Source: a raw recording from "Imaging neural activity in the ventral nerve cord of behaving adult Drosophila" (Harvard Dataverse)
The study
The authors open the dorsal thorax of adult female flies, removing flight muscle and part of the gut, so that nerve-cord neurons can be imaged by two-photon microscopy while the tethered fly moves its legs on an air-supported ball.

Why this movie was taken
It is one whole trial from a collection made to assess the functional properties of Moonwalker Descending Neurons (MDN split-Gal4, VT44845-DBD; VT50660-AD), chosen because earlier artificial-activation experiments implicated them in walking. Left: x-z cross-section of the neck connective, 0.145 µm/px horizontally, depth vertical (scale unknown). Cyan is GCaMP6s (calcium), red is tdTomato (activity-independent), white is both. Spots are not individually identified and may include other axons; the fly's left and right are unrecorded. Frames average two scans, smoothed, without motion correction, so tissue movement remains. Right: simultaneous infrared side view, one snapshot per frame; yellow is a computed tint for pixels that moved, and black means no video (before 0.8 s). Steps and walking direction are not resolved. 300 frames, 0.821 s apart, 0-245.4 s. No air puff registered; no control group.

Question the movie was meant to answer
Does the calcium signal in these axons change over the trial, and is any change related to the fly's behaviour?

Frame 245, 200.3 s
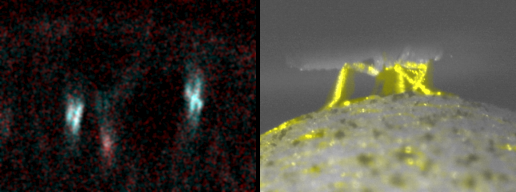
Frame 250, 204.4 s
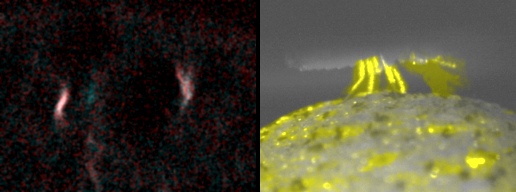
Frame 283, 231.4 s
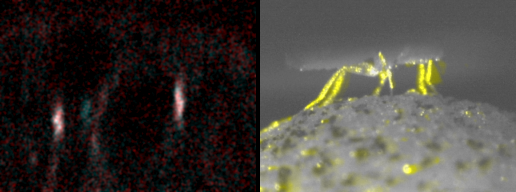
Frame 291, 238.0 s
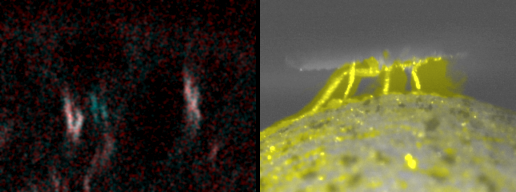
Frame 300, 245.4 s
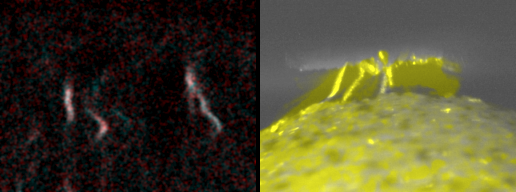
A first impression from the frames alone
Calcium during ordinary vigorous walking falls below the level held while the fly stands. Seen: tdTomato dominates both groups at 215-229 s with most of the ball moving. GCaMP6s partly recovers as the fly stops at 231.4 s, holds a modest level through 235.6 s on a still ball, and is low again by 239.7-242.9 s of walking. The 189.6 s stand shows a similar modest level, followed by very low calcium at 193-197 s of driving. Inference: the axons may have tonic activity at rest that is suppressed during walking, presumably forward, so their signal would move both ways around a resting level. Known: competing locomotor commands often inhibit one another. The counterexample is 6.6-8.2 s, when calcium fell during quiet, though that could be decay from an earlier high.

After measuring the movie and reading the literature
Standing can keep backward-walking neurons' calcium raised
In all nine quiet stands found in three flies, average calcium in axons labelled as backward-walking neurons was above that movie's typical walking level, but clearly beyond chance in only one fly, and one stand sank to the walking level, so this is not a fixed resting level that walking has been shown to push down.

What fails comes first. In the movie where the claim was made, the rest-walk offset does not beat chance (0.74 v 0.61, p=0.26), and walking frames with equally bright red have median 0.78. Pooled comparisons were not significant in any of four movies. Hyperpolarisation, walking direction and a calcium-insensitive green control cannot be tested here, so suppression below rest remains untested.

The described sequence is nevertheless in the pixels: ratio about 0.3-0.57 in walking, 0.71-0.82 on a still ball, and 0.57 soon after restart. The rise began before the stop, and walking reached 0.75-0.9 a few seconds later. Undistorted walking frames are also low.

Counting stands rather than frames gives more. Mean ratio exceeds the movie's walking median in 9 of 9 quiet stands from three flies (joint shift p=0.001), 7 of 9 exceed its upper quartile, and 8 of 9 end above the median. Only fly1 is individually beyond chance (p<0.004; fly3 0.067; main 0.30). Fly1 supplies the clearest cases: a 30 s stand above 1.3 for about 17 s and still 0.83 at its end, and a motionless climb from 0.44 to 0.91. Neither looks like residual indicator decay. Yet another planted stand fell to 0.32, the walking level. Stands share no fixed level.

What the forelegs do explains some of the variability. The reader's counterexample near 6-8 s includes foreleg movement. Calcium falls in 9 of 9 foreleg bouts (median -0.22/s); quiet bouts average near zero, though 4 of 9 fall (p=0.0004; fly3 alone, 8 v 4, p=0.004). Axon green carries the change; red shifts slightly (p=0.04) and neighbouring green does not differ. Five foreleg bouts still average above walking because they start high. The rule was chosen after looking, eight foreleg bouts come from one fly, and two quiet bouts include brief foreleg movement. The fall is no faster than quick falls in walking, so lost drive is sufficient.

Could processing create this? Two-scan averaging, smear and clipping could inflate the main movie's offset: red and centre green also drop in walking there. They do not readily produce slow changes within motionless bouts, or fly1's 2.5-fold change while centre green relative to red changes about 10%.

The nearest paper is the source, PMC6197219. It reports activity before brief backward walking using event-triggered, baseline-subtracted traces. Its figures were unavailable. What appears new is limited: calcium that is raised and sometimes sustained in quiet stands, and declining in foreleg stops, in three flies. Cause and function are inference. The next test is pre-specified stands, foreleg bouts and forward walking across the full archive with treadmill velocity.

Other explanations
1. Tonic resting activity actively suppressed by walking (first reader), about 20%. For: 9 of 9 stand means above walking median; fall 0.83 to 0.39 within about 4 s of restart in fly1. Against: a planted stand at walking level; rise before the stop in the main movie; no common resting level. Needs membrane-voltage recording and walking direction; neither can be run.
2. Motion smear, display floor or two-scan averaging, about 10-15% as main cause, higher for the main movie alone. For: axon red is lower in walking (0.59 v 0.75, main left); main centre green falls with it, also relative to red (0.205 to 0.157); red-matched walking is 0.78. Against: undistorted walking frames low; 0.44 to 0.91 rise and foreleg falls occur on a still ball; fly1 centre/red changes about 10% while the MDN ratio changes 2.5-fold. A calcium-insensitive green control is absent; the centre spot is only a stand-in.
3. Decay of a burst at the stop, about 30% as a contributor to most stands. For: 4 of 9 quiet bouts fall and some start after high signal. Against: 5 of 9 rise slightly or clearly, and the long plateau.
4. Active inhibition by foreleg grooming rather than lost drive: cannot tell; foreleg falls (-0.22/s) are within fast walking falls (10th percentile -0.16 to -0.28/s).
5. Residual air-puff response: no puff registered in main or fly1; in fly3_1612 puffs at 159-176 and 230.8 s lie near some bouts, not separately tested.

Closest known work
Nearest: PMC6197219 (passages opened), same cells and archive; phasic activity before backward walking. Left as new: a raised, sometimes sustained level in planted-leg stands and decline in foreleg stops.
PMC9605690 (passages opened): about 100 descending neurons per fly; very few encode resting, none best explained by front-leg rubbing; no MDN identified as rest neuron in passages read.
PMC11446846 (passages opened): BRK neurons active in a subset of halts, in grooming and ball-pushing; different cells, MDN used for co-activation.
PMC6097840 (passages opened): larval MDN active in backward, little or none in forward crawling; no standing comparison.
PMC7710706 (passages opened): downstream effects of MDN activation.
PMC13001486 (searched within): nothing found on native activity at rest.

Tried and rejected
Pooled rest-walk medians: stands higher in all 4 movies but p=0.26, 0.12, 0.42, 0.08; not significant in any. In 170515_fly3_1643 all still frames are foreleg bouts, and both bouts long enough to score average below the walking median. Spearman motion-ratio correlations negative in all four, but autocorrelation makes their p values unusable. Red-matched walking 0.78, no lower than stands. Foreleg movement against level among still frames was inconsistent: r=+0.57, -0.27, -0.75, -0.45; the rule concerns slope, not level. Walking direction was not attempted.

